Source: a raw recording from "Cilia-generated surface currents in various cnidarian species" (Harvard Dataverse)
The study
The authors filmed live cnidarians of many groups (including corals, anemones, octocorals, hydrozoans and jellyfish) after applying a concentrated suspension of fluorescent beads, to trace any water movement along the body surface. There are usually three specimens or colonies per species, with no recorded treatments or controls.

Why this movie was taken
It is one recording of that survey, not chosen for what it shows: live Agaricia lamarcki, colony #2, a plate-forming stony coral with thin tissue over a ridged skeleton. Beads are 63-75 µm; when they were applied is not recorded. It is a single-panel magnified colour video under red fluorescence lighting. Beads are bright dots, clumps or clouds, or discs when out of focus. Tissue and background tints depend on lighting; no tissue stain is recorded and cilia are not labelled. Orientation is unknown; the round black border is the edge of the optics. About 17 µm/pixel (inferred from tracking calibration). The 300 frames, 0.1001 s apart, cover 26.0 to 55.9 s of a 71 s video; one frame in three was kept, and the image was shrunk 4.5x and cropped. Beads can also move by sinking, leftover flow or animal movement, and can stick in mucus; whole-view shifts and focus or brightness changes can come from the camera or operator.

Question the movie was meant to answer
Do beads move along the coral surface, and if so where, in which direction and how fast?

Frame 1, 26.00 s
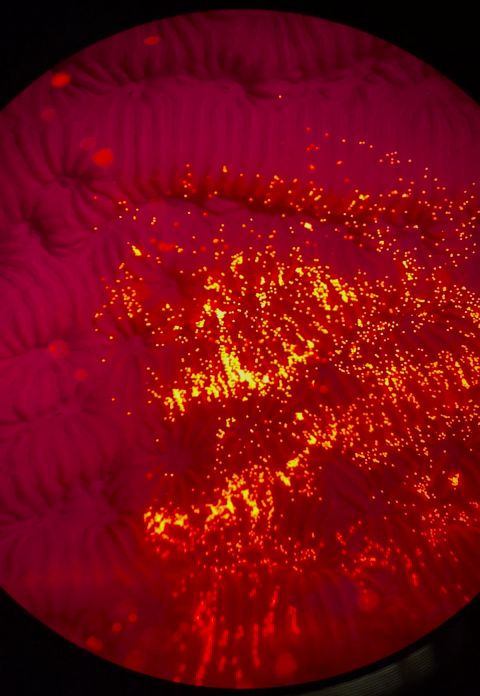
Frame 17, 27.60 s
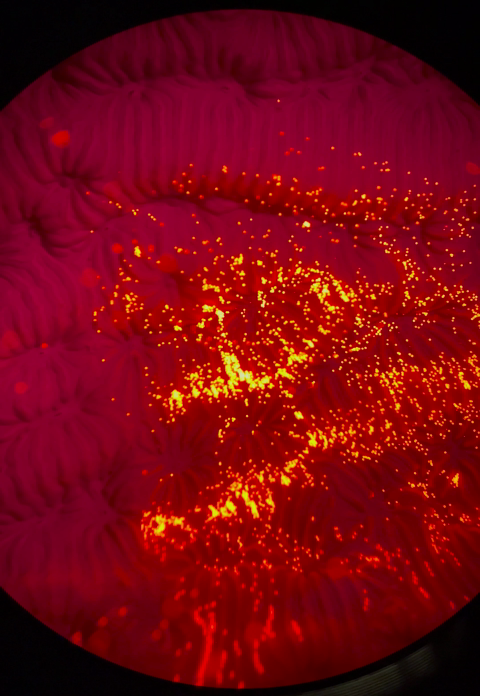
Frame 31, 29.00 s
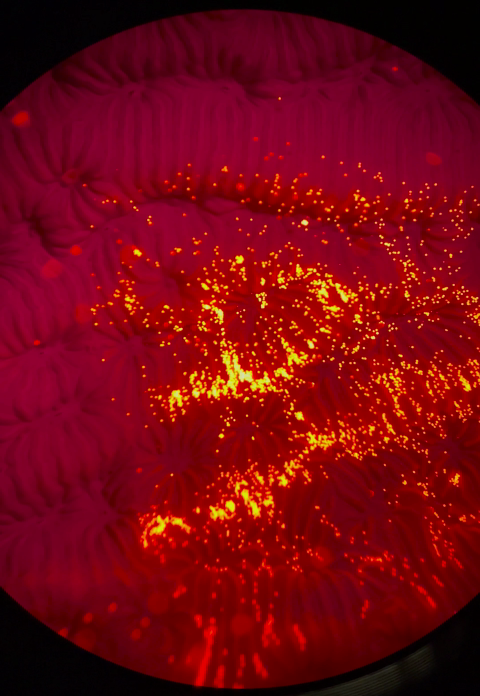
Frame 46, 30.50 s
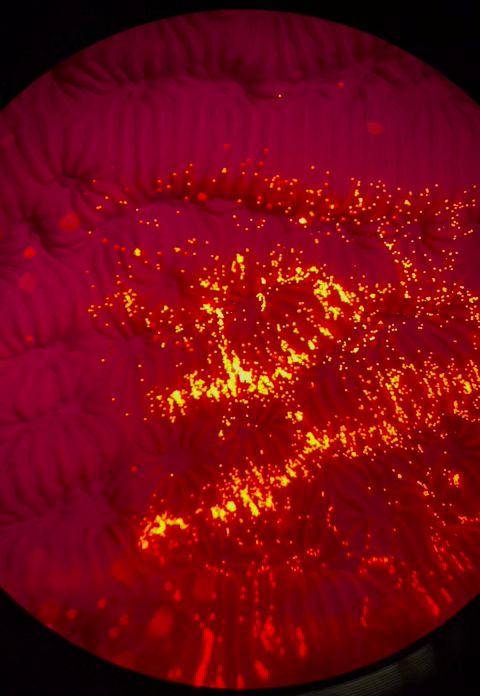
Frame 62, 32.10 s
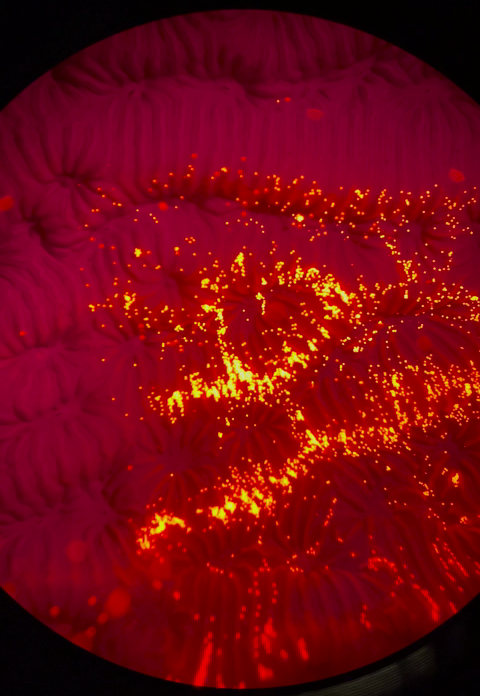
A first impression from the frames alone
A lone bead goes to and fro in place with a shrinking, quickening cycle. Seen: one isolated bead stays at the same site throughout while swinging along the ribs. Its swing falls from about 80 to 25 µm and its cycle from nearly 5 to about 2 s. Inference: it may be spiralling into a small near-surface eddy at the ridge edge. If the path were circular, its orbital speed would change much less than its period (roughly 50 to 40 µm/s from those figures). Since the late swing is smaller than one bead, an off-centre bead or doublet spinning in place, or a bead winding up on a mucus strand, could also explain it. Each would imply a local surface drive of a kind not seen elsewhere in this movie.

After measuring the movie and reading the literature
Bead spirals inward in a coral surface eddy
A single tracer bead beside a row of coral polyps went round one spot about ten times in 30 seconds, in ever smaller and quicker loops, probably caught in a tiny water eddy; other beads circled in place at several sites on both colonies filmed, but most of them did not spiral inward.

What cannot be tested here comes first: cilia were not arrested, mucus was not labelled and the water itself was not imaged. What follows shows movement; its cause is inferred.

A lone bead beside a polyp row of Agaricia lamarcki keeps returning over one spot. Its along-rib swing falls from about 95 to 25 µm and its period from 4.8 to 1.9 s, with jitter of about 0.7 µm and still ribs around it. In separate cycles the size fell at 9 of 9 steps and the period at 8 of 9, or 8 of 8 and 6 of 8 when timed from the other turning point. It is a loop rather than a swing: the sense of rotation is the same in 10 of 10 cycles, and path speed changes little while the loop contracts.

The first reader thought such a local drive would be unique in this movie. It is not. Circling tracks number 17 of 1,140 here (16 sites) and 14 of 691 in colony 1 (12 sites); a null that keeps each axis's spectrum passes 1-3 and 1-4, and stricter thresholds leave 7-8 sites per movie. Isolated beads are seen circling, though some tracks are clumps. The inward spiral is less common: with arrival paths removed, 12 of 29 tracks shrink, 6 grow and 11 are steady, and 8 both shrink and quicken.

A small ciliary eddy seen obliquely is the best explanation (about 65%). The target's period falls with size towards a finite value (intercepts 0.71 and 0.96 s, intervals above zero), as an eddy core predicts. A winding mucus strand (15%) fits the constant speed but predicts a zero intercept; one distorted turn-based fit gave a negative value. An off-centre spinning bead could explain only the last, sub-bead orbits. Pulsing overhead flow correlates with the bead in the first 10 s (up to 0.73), not in the last 10 s (up to 0.26), so early shaping by it remains possible. Projection hides height, and the excerpt hides the bead's arrival and end.

The source study (PMC13111671) describes no such orbit in the passages read; its figures and movies were unavailable. Coral ciliary vortices are known: 200-500 µm in Porites (PMC7200650), and 0.25-0.53 mm with a rotation of about 6 s in black corals (PMC13319206), the nearest result. What is left as new is the species, the smaller and quicker loops, and one bead followed through ten contracting turns.

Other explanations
1. Camera, animal motion or tracking error: excluded (<1%); two neighbouring circling beads kept other periods at the same times (1.3-1.5 s and 2.6-3.3 s).
2. Forcing by the pulsing overhead flow: 5%. For: in the first 10 s overhead speed correlates up to 0.73 with the bead's (best of 21 lags and two components, two to three cycles), so early shaping is not excluded. Against: at most 0.45 in the middle and 0.26 in the last 10 s, on sparse late tracks.
3. Winding up on a mucus strand: 15%. For: nearly constant path speed on a shrinking path. Against: constant-speed winding needs period proportional to size, and the non-overlapping fits have intercepts above zero. One turn-based fit gave a negative intercept (-1.05 s), driven by a first 'turn' of 9 s that spans two slow swings. A strand was not seen, but mucus is unstained.
4. Off-centre bead spinning or rolling in place: 10% for the late phase. For: late orbit (27 x 21 µm) smaller than the bead. Against: cannot give the early 95 µm swing.
5. Simple oscillation without circulation: 5%; against it, same sense in 10 of 10 cycles.

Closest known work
Nearest: PMC13319206 (opened, passages). Black corals; microscale PIV shows ciliary vortices 0.25-0.53 mm across, one rotation about 6 s, and it cites vortical flows in at least five other scleractinian species. Same: persistent eddies near polyps. Differs: species, larger and slower eddies, cilia inhibited there, and no single bead's shrinking orbit in the passages read.
PMC7200650 (opened, passages): Porites lutea, cilia-generated vortices 200-500 µm, absent when cilia are arrested. No trapping or inward spiral in the passages read.
PMC4169935, Shapiro et al. 2014 (not in the open collection; known only from citations): vortical ciliary flows in reef corals.
PMC13111671 (opened in part): the source study; no orbits in the passages read.
PMC5799192 (not opened, search listing): mucus swirls over cultured human airway epithelium.
Bouderlique et al. on scleractinian surface flow: searched for, not found.
Left as new: Agaricia, loops of tens of micrometres turning in about 2-5 s, and one bead followed through ten contracting turns.

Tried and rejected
General inward capture: an earlier count of 14 shrinking to 5 growing included arrival paths; with these removed it is 12 to 6 with 11 steady, so the claim was dropped. Step-shuffle null (0 passes): too lenient; replaced by phase randomisation. Stricter thresholds leave fewer sites: 7-8 in the main movie and 7-8 in colony 1, null 0-3. First cycle-count screen: listed drifting and clumped beads, replaced. Turn-based period fit for the target: distorted by the first 9 s turn, replaced by non-overlapping swing cycles. Overhead forcing: early correlation only. Handedness: 14 of 17 tracks one way in the main movie, 7 of 14 in colony 1; no claim. Some circling tracks are clumps or doublets, not single beads.

